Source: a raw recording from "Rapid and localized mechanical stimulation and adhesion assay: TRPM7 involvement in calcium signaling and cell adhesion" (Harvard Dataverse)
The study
The authors built a device that vibrates a glass probe on a soft gel beside a cultured human umbilical vein endothelial cell (HUVEC), and recorded intracellular calcium. One series varies the gel coating; another compares TRPM7 siRNA with non-targeting siRNA.

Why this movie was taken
It is one of many recordings in the coating series, in the fully coated control condition (20 kPa polyacrylamide, Sulfo-SANPAH-activated, fibronectin-coated, no siRNA, 37 C). Cells express the calcium FRET sensor Cameleon. Left: DIC. Right: same field, YPet/ECFP ratio (higher = more calcium), log colours: blue <=1.5, cyan 2.0, green 2.7, yellow 3.7, red >=5. Brightness follows sensor fluorescence; colour in dim areas is unreliable. 40x widefield; pixel size not recorded (about 0.4 µm, inferred). The 17 frames are unevenly spaced: 0, 30, 60, 90, 120, 209, 215, 225, 235, 245, 255, 265, 275, 285, 315, 345, 375 s. The stimulus (about 207 Hz) falls between frames 5 and 6, while imaging was paused; the vibration is not filmed and the probe position is not logged. Fluorescence was smoothed and background-subtracted, with no bleach or drift correction.

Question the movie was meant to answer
Does the cell's calcium ratio change after the gel beside it is vibrated, and if so when, where and for how long?

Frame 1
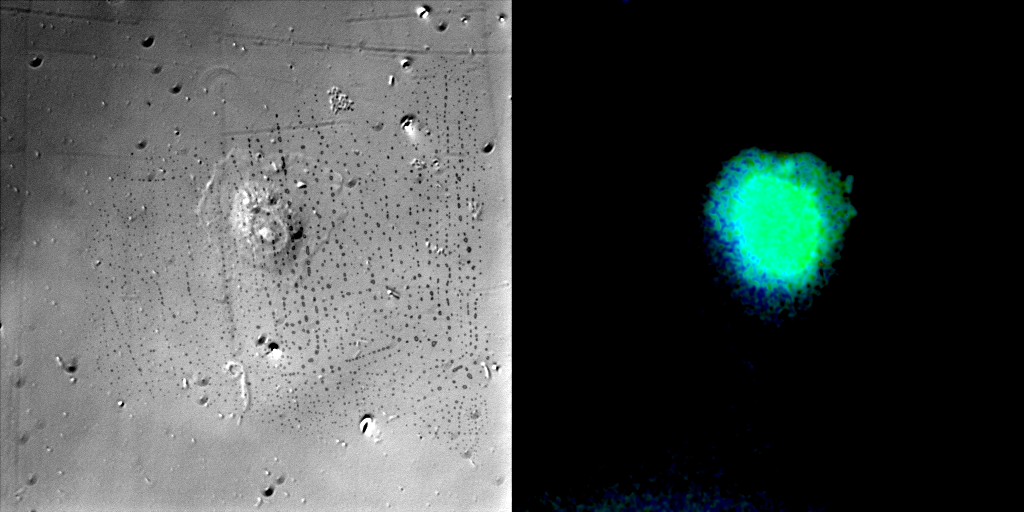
A single HUVEC, with no neighbour in view, is resting on a soft fibronectin-coated gel, and its cytosolic calcium appears low and fairly even. It has adhered and spread: DIC shows a thick, granular centre around an oval nucleus, ringed by a thin lamella with a faint ruffled edge. Cameleon signal is strongest over that centre, where there is more cytoplasm to hold sensor; there the ratio is about 2.25 (roughly 2.1 to 2.4 from place to place), with no hot spot or wave front. The mottled values in the thin margin come from too little sensor to reveal a real calcium gradient.

Endothelial cells generally keep cytosolic calcium near 100 nM by pumping it out of the cell and into the ER. Calcium can rise through plasma-membrane channels, including stretch-sensitive ones and TRPM7, or through IP3-triggered ER release. When it binds Cameleon's calmodulin, the sensor folds, FRET increases and the YPet/ECFP ratio climbs.

Fibronectin binds integrins, which connect the gel to actin, so vibration beside the cell should tug on its adhesions and cytoskeleton. The experiment asks whether that pull opens a calcium route. One frame cannot prove a steady baseline; the remaining pre-stimulus frames must show whether this cell also fires spontaneously.

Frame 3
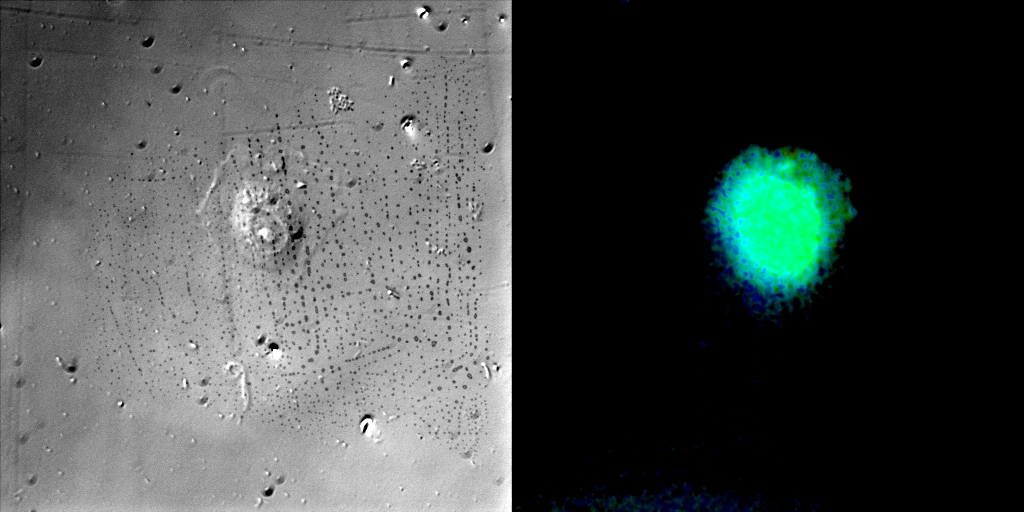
The cell is holding its resting calcium level: across the first three samples (about 60 s by the recording schedule), the ratio over the thick centre stays at 2.26 to 2.28, with no wave or local rise. Calcium leaking into the cytosol is therefore probably being matched by pumping back into the ER and out of the cell. The changing speckle in the thin margin is still sensor-poor noise. This begins to support a quiet baseline, although a transient much shorter than the 30 s sampling gap could have been missed.

The cell is not mechanically idle, however. In DIC, the ruffle along one side of the lamella changes from a short, curved ridge to a longer, straighter one and draws in toward the cell body by about 2 µm along its middle, while the nucleus and granular centre stay put. Actin assembly and disassembly probably reshape this edge, with myosin or retrograde actin flow pulling it back. The cell does this without a detectable global calcium rise, so ruffle withdrawal alone need not alter the baseline.

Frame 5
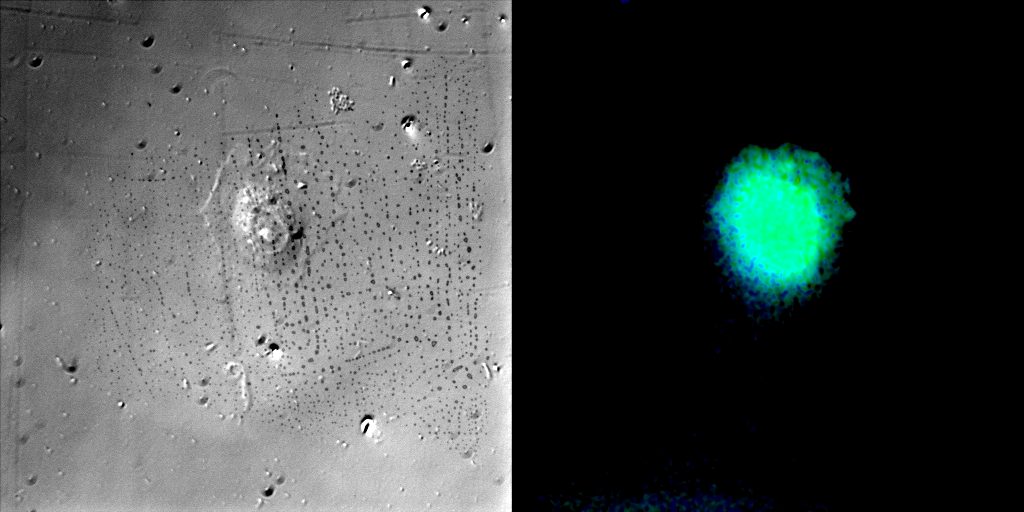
The cell reaches the end of its baseline without firing: this is the fifth and last sample before the stimulus (120 s by the recording schedule), and cytosolic calcium over the thick centre is still low and even. The ratio there is 2.24, against 2.28 two samples earlier. A change of 1 to 2% is hardly larger than the scatter between baseline samples, so it does not establish that calcium or sensor bleaching is moving in a definite direction.

The ruffle persists along the same side of the lamella and keeps drawing in, by roughly another 1 µm along its middle, while the nucleus and granular centre stay put. This part of the edge is therefore retracting gently, by about 3 µm since the start, but the cell body is neither migrating nor contracting visibly.

Five quiet samples make frequent, long spontaneous transients unlikely, though brief ones could fall between them. A clear rise after the stimulus would stand out against this baseline.

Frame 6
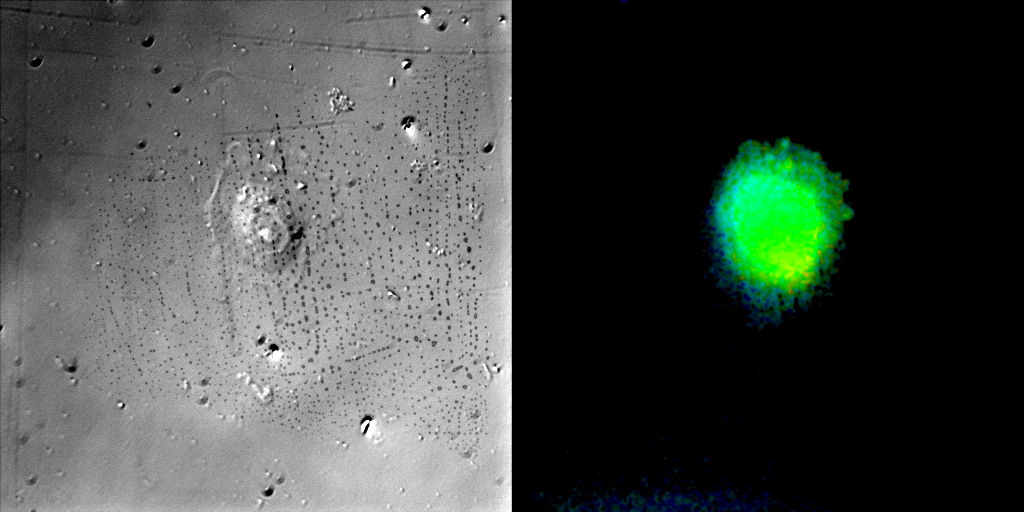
The cell's calcium is now raised in the first sample after the vibration (209 s by the recording schedule, 89 s after the last baseline sample), and very unevenly. The ratio over the thick centre climbs from 2.24 to 2.64 overall: it reaches about 3 just beyond the nucleus, a third above baseline, but only 2.4 at the opposite end of the centre, about 7% up. Bleaching could not produce so steep a gradient.

That fits a graded, mainly local response. In earlier work with this kind of device, most HUVECs rose globally, with the far side gaining more than half as much as the near side, while a fifth responded mainly near the probe; stretch-activated entry was proposed as the trigger and IP3-driven ER release as what spreads it [PMC3203865]. Here the high side probably faced the probe and the amplifying release was probably weak, but one sample could also catch a larger event already fading. A loose strand on the gel beyond that side changed shape during the gap, a weak hint of where the disturbance was.

The ruffle has curled at one end but moved in by only about 1 µm at most, while the cell body remains attached. Because this edge was already retracting, that need not be a response. The timing fits stimulation, though a spontaneous transient remains possible.

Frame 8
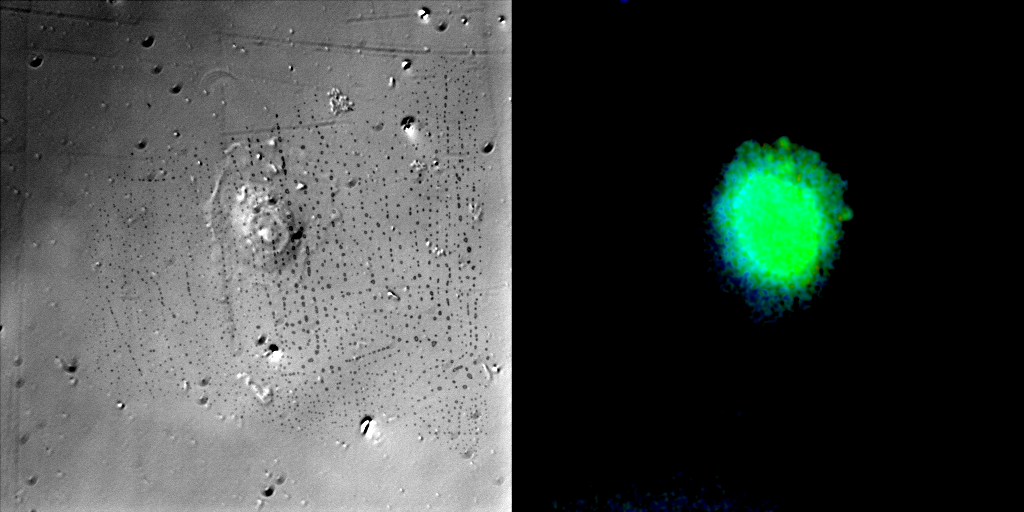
The cell is already clearing its calcium. Over about 16 s by the recording schedule (209 to 225 s), the ratio over the thick centre falls from 2.64 to 2.52 and then 2.45. The high region beyond the nucleus drops fastest, from about 3.0 to 2.7 in the first 6 s and 2.5 by 225 s, so roughly half of its excess over the far side goes in those 6 s and about three-quarters in 16 s.

The far side hardly changes meanwhile, holding at 2.40 for 6 s and easing to about 2.36. No front crosses the cell, but this flattening gradient is what local removal combined with diffusion from the high side would give. It favours a transient in decline, whose peak may have passed unseen. Its source is still unknown.

ER pumps (SERCA) and plasma-membrane calcium pumps are probably now outpacing entry and release. Bleaching is unlikely to explain so rapid and uneven a fall. The ratio still sits about 8% above baseline, so recovery is incomplete.

The ruffle and cell body barely change, so calcium falls without visible contraction or detachment.

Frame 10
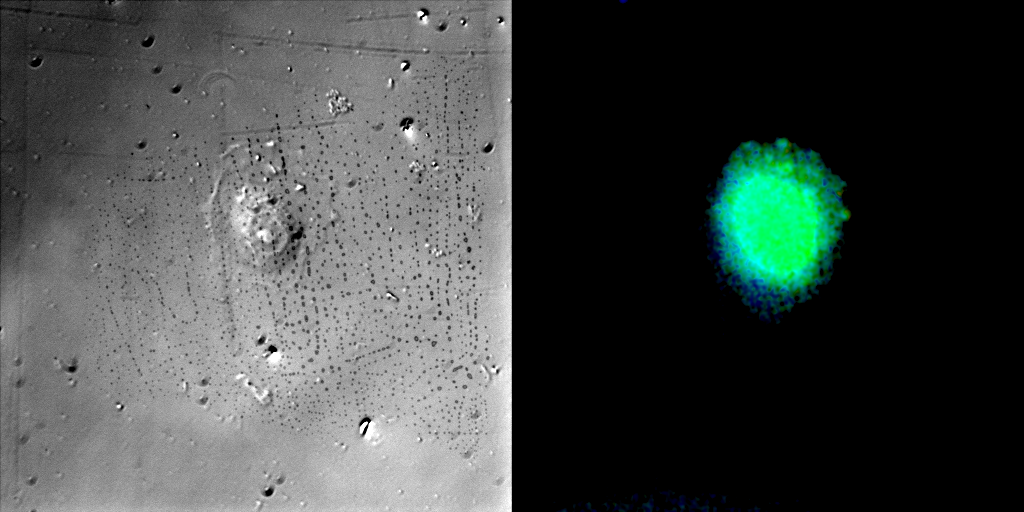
The cell finishes the main part of its calcium clearance and then stops. Over these 20 s by the recording schedule (225 to 245 s), the ratio over the thick centre falls from 2.45 to 2.34 by 235 s, as fast as in the previous 10 s, and then stays at 2.35. It halts about 4% above the pre-stimulus level of 2.25 rather than at it. The side beyond the nucleus stays slightly higher, with a gradient smaller than at 225 s, and no new focus or wave appears.

SERCA and plasma-membrane pumps slow down as calcium drops, so the cell could come to a new balance with a little continuing entry, or with calcium coming off buffers. The samples are too sparse to give the shape of the decay. Bleaching is a poor explanation for a fall that stops this abruptly.

There is no sign of a second release so far. The ruffle and cell body hold their shape, so the cell remains attached and uncontracted as calcium settles.

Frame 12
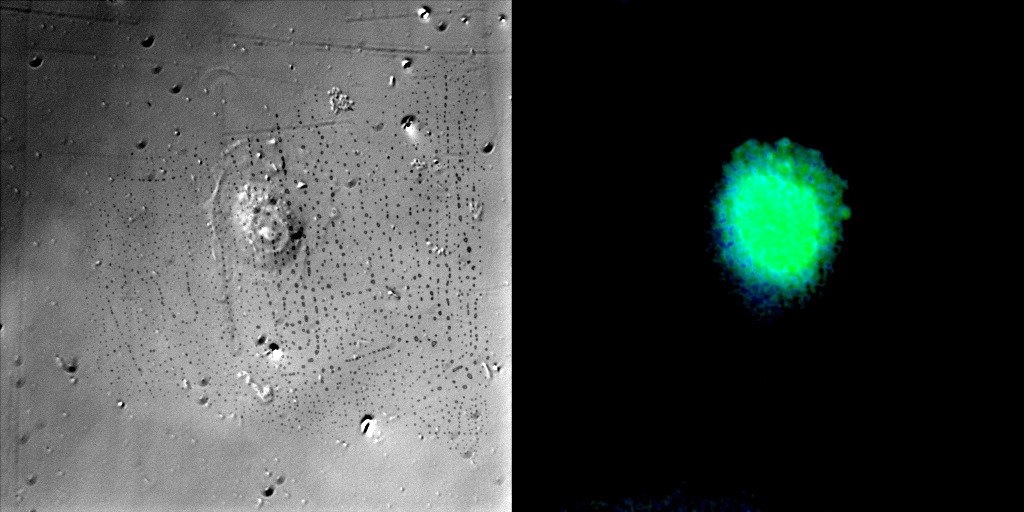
The cell has stopped lowering its calcium measurably and has settled slightly above its pre-stimulus level. Over these 20 s by the recording schedule (245 to 265 s), the ratio over the thick centre holds at 2.35 to 2.36, about 4% above the baseline samples, which varied by only about 1%. Entry and ER leak are probably once again balanced by SERCA and plasma-membrane pumps, but at a marginally higher calcium level or with a slightly altered sensor signal.

The side beyond the nucleus is still faintly higher than the opposite end, by about 0.1 in ratio, a difference that was essentially absent before the stimulus. It does not shrink clearly in this interval, so a little local entry or slow release may persist there. No new focus or wave appears, so there is no sign so far of the repeated ER release that drives calcium oscillations in some stimulated endothelial cells.

The ruffle persists and the cell stays spread. Debris on the gel shifts by more than the nucleus does, so the small displacement is stage or focus drift rather than migration or contraction.

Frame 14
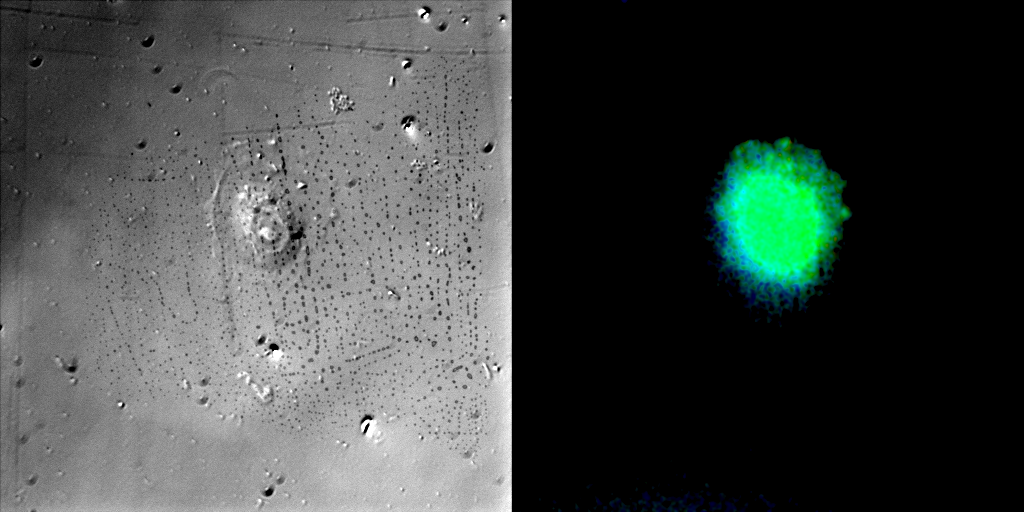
The cell loses the last of its calcium gradient while its overall level stays steady: over these 20 s by the recording schedule (265 to 285 s), the ratio over the thick centre stays at 2.34 to 2.39, with no new rise or wave. The faint excess beyond the nucleus shrinks from about 0.1 to within the small differences seen before the stimulus, so diffusion and pumping have probably evened out what remained. It was leftover calcium, or lingering local entry, rather than a fixed offset.

The whole centre nevertheless stays about 3 to 6% above its baseline. Entry and leak are probably matched by pumping at this slightly higher level rather than calcium still being cleared.

This strengthens the reading of a single transient, although its full duration is unknown because its start, and perhaps its peak, fell in the unfilmed gap. If the vibration opened a calcium route on that side, the route has probably closed or its flow has become too small to leave a gradient. The ruffle and cell body hold their form, with no visible delayed contraction or retraction.

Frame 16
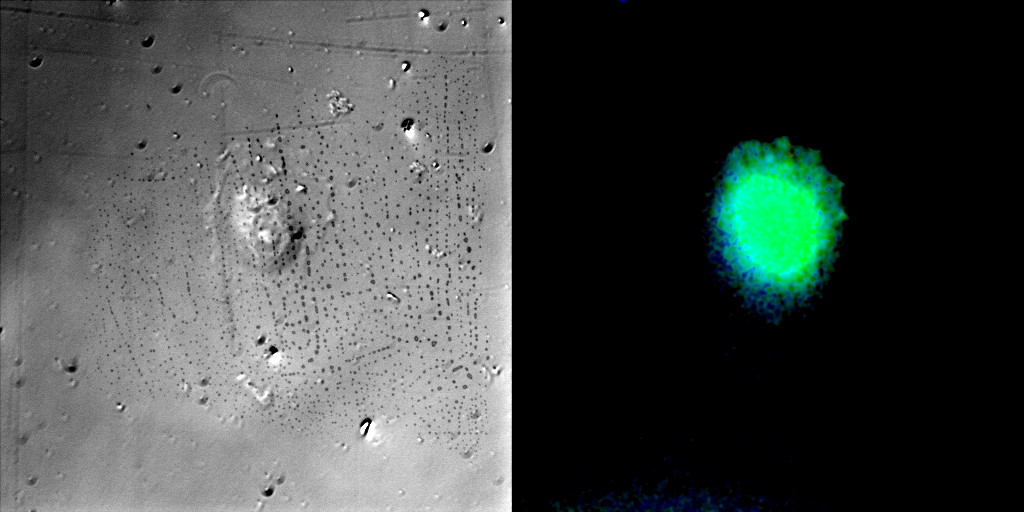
The cell continues to rest after its transient: over these 60 s by the recording schedule (285 to 345 s), the ratio over the thick centre goes from 2.39 to 2.37 and 2.35, changes no larger than the scatter between samples, with no new rise or wave. Calcium has now shown no measurable rebound for about 100 s, so entry and ER leak are probably still matched by pumping. That argues against slow, repeated ER release. Sampling is back to every 30 s, however, so a brief spike could be missed.

The side beyond the nucleus is no longer higher than before the stimulus, yet the whole centre stays about 4 to 5% above baseline. A small sustained entry could do this once diffusion has spread the calcium evenly, but so could a lasting change in the sensor's optical baseline.

The cell stays attached and spread. Its ruffle looks fainter and more broken and its nuclear outline less distinct, but focus has also shifted, so I would not infer ruffle disassembly or a change in cell height.

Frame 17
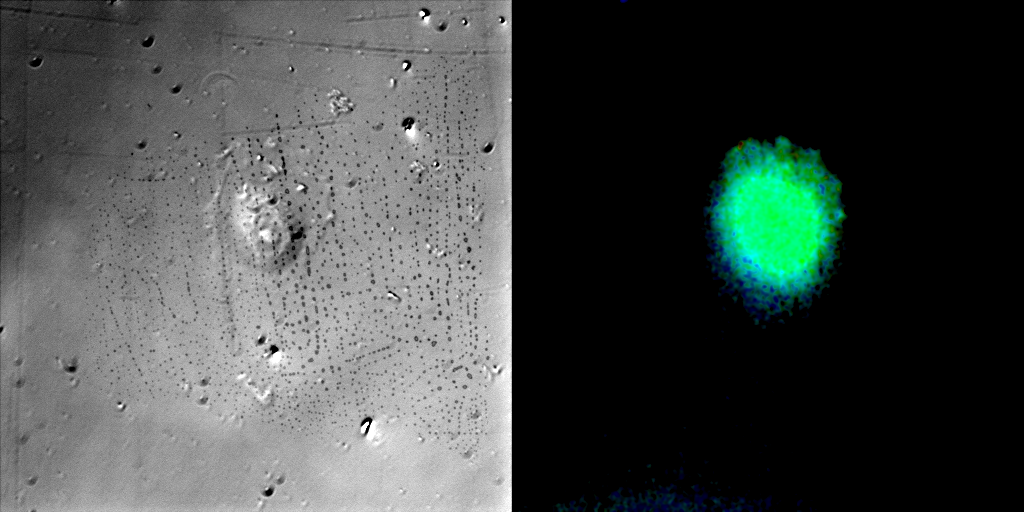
The cell ends the recording at rest: over this last interval (345 to 375 s by the recording schedule), the ratio over the thick centre remains at 2.35 to 2.37, with finer mottling but no wave or lasting focus. An isolated high speck at the thin margin is sensor-poor noise. Calcium has therefore shown no measurable trend for about 140 s, so entry and ER leak are probably still balanced by pumping, about 5% in ratio above the pre-stimulus level.

Overall, the cell shows one modest calcium rise after vibration, steeply graded from about a third above baseline beyond the nucleus to about 7% at the far end. The ratio falls mostly within 16 s of the first post-stimulus sample and levels off by 235 s, and the gradient is gone by about 285 s. Its onset, peak and total duration lie partly in the unfilmed gap. This cell alone cannot separate channel entry from ER release, nor fully exclude a spontaneous transient.

The ruffle is still present and the cell remains spread, so the transient left no visible lasting contraction or detachment.

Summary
Times follow the recording schedule. A lone HUVEC keeps cytosolic calcium low by balancing entry and ER leak against pumping, while integrins link its actin to the gel. From 0 to 120 s the cell was quiet: its Cameleon ratio over the thick centre stayed at 2.24–2.28, while a ruffle on one side of its lamella reshaped and drew in by about 3 µm.

At 209 s, the first sample after vibration, calcium was raised (2.64 overall), steeply graded from about 3 beyond the nucleus (a third above baseline) to 2.4 at the opposite end (about 7% up). The overall ratio fell to 2.45 by 225 s and 2.34 by 235 s, probably as SERCA and plasma-membrane pumps outpaced entry and release. It then stayed level at 2.34–2.39 to 375 s, about 5% above baseline, with no detected second rise; a faint excess on the high side lingered to about 265 s and was gone by 285 s. The cell remained spread, with no visible contraction or detachment. This movie does not show the calcium source. In earlier work, calcium chelation and stretch-channel blockers reduced such responses, while blocking PLC or depleting the ER made them mainly local [PMC3203865].

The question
Partly. Calcium rose modestly between the last baseline sample (120 s, labelled 94 s) and the first post-stimulus sample (209 s, labelled 117 s). The rise was detectable across the thick centre but the far end gained only about a quarter as much as the side beyond the nucleus, so it resembles the mainly local responses described for a minority of control cells, not the global type [PMC3203865]. It fell mostly by 225 s (labelled 164 s) and levelled off by 235 s (labelled 188 s). Onset, true peak, direction of spread and full duration were lost in the 89 s gap. Five quiet samples and the timing favour a response to vibration, but one unrepeated event cannot exclude a spontaneous transient. The thin margin held too little sensor to read, and because the probe position is not logged, the high side can only be presumed to have faced it.

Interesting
1. The cell settled slightly above its baseline (2.34–2.39 against 2.24–2.28) and stayed there for 140 s. Slow entry or a shifted pump–leak balance could do this. Confidence is moderate that the ratio is offset, since it exceeds the baseline scatter and three other cells of the dataset with little or no response ended within about 1–2% of theirs, and low that it is calcium rather than an optical change. Record unstimulated cells with bleach correction, then remove external calcium.

2. The response was graded rather than global, and the high side cleared fastest. Two other cells under the same coating flooded throughout, while a third showed a small rise confined to one side. Stretch-activated entry near the probe without strong IP3-driven amplification could explain this; so could late sampling of a larger event. Confidence is high for the gradient and low for its cause. Image fast through stimulation with the probe in view, varying its side and blocking ER release or entry.

3. The ruffle withdrew by about 3 µm during the quiet baseline and hardly further afterwards, suggesting that edge retraction needs no global calcium rise. Confidence is moderate for the withdrawal, which greatly exceeds stage drift, and low for its mechanism. Image labelled actin with a membrane-targeted calcium sensor, with and without Arp2/3 or myosin inhibition.

